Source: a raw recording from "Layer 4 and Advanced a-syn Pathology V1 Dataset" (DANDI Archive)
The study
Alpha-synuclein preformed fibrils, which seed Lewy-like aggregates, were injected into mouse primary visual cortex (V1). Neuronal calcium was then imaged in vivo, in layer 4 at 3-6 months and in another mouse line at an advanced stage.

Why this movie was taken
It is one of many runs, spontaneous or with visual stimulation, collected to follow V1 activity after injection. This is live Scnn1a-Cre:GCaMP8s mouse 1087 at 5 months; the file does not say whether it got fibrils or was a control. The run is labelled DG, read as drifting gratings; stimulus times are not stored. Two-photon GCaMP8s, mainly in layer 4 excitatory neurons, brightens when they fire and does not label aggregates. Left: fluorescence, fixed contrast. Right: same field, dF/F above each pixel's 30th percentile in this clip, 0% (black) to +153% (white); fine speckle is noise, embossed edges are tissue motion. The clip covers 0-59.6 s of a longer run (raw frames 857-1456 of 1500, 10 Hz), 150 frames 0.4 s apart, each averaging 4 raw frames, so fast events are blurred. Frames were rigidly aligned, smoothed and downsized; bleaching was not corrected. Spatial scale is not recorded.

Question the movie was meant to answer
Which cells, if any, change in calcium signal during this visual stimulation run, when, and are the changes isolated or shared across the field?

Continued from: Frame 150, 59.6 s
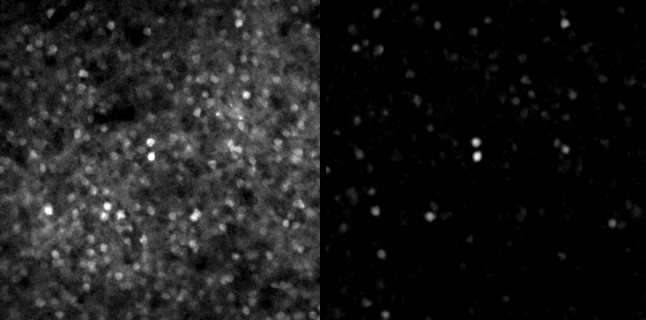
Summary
Layer 4 excitatory neurons of mouse V1 generally receive thalamic visual input and amplify it through recurrent connections, while inhibition keeps firing sparse. GCaMP8s reports their firing through calcium entry and clearance. Here the network alternated between near silence and brief shared lifts, with a partly different set of neurons leading each time. One neuron above the vessel dominated at 0.0 s; a shared pulse at 2.4 s was followed by a stronger one at 6.0 s, a lower-left cluster led at 13.2-15.2 s, and further lifts came at 21.2, 22.8-25.2, 26.4, 28.0, 28.8, 30.4 and 32.8 s. Lifts were irregular, often 1 to 2 s apart, and usually ended within a second or so, with neuropil fading before somata. About 13 cells on average stood clearly above local neuropil until about 37 s, only about 5 from then until 56 s, and about 14 in the last seconds. In the quiet period a few neurons carried most activity: a lower-left cell saturated in three bouts between 42.8 and 46.8 s, and an adjacent pair near the vessel rose from 52 s and stayed saturated at 56.4-59.2 s, probably through repeated spiking. Motion or refocusing contributed to several lifts, especially at 46-47.6 and 56.4 s.

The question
The movie answers partly. It clearly shows which cells changed and when. Several came back: the cell above the vessel (0.0, 6.8 s and weakly 31.6 s), the vessel-edge neuron (2.4, 6.0, 28.0 and 30.4 s), the lowest cell of the lower-left cluster (13.2-20 s and 32.8-39 s), and one stacked-pair neuron (25.2-32.4 s and again 42.8-47.6 s). The pair near the vessel was silent before 50 s. Both patterns occur. At 2.4, 6.0, 14.4-14.8, 30.4 and 58.8 s many separated somata rise with or just after neuropil, whereas at 29.6, 45.6 and 55.6 s a few somata stand out over dark neuropil. Sharing among somata is limited: even at 6.0 s only about 25 of some 200 detected cells are active, little more than the roughly 22 that shuffled timing can produce. Neuropil is shared far more widely, as in layer 2/3 of mouse V1, where it is coherent over at least 200 µm [PMC5519560]. Field-wide lifts of similar size also occur in a spontaneous run from this mouse a month earlier, so lifts alone do not show grating responses. Without stimulus times, the movie cannot show which changes were grating-driven, nor link any to pathology.

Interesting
1. The adjacent pair near the vessel is silent before 50 s, then rises together at 52.8 and 54.4 s, partly fades, and jumps to saturation within one step at 56.4 s. The two traces are very similar (correlation about 0.9 from 52.4 s on). Common thalamic or recurrent input is possible. Co-activation is fairly certain; its cause is not. Test: correlate these cells across the full run at 10 Hz, measure their tuning, then record both electrically.

2. Some neurons stay bright for several seconds while neighbours turn over, and do so twice: the lowest cluster cell saturates at about 13.6-16.8 and 33.2-36.8 s, and the stacked-pair cell is strong for about 7 s from 25.2 s and 5 s from 42.8 s. In its second episode it dims and re-saturates at 44.4 and 46.0 s, so repeated bursts are likelier than slow clearance; pathology is only a speculation. Confidence is fairly high for that cell, moderate for the other because saturation hides decay. Test: unclipped traces, simultaneous electrophysiology, and fibril-versus-control comparison with post-mortem aggregate staining.

3. Neuropil rises before most somata at 23.6 and 27.6 s, and is strongest around the lower-left ensemble at 21.2 and 28.0 s. Local shared input could explain this, but with low confidence: mean somatic signal trails neuropil by about one 0.4 s step, which slower somatic decay alone could produce, and focal shifts and out-of-focus signal also contribute. Test: neuropil-corrected traces with a calcium-insensitive reference label, pupil and running records, and imaging of thalamic axons.

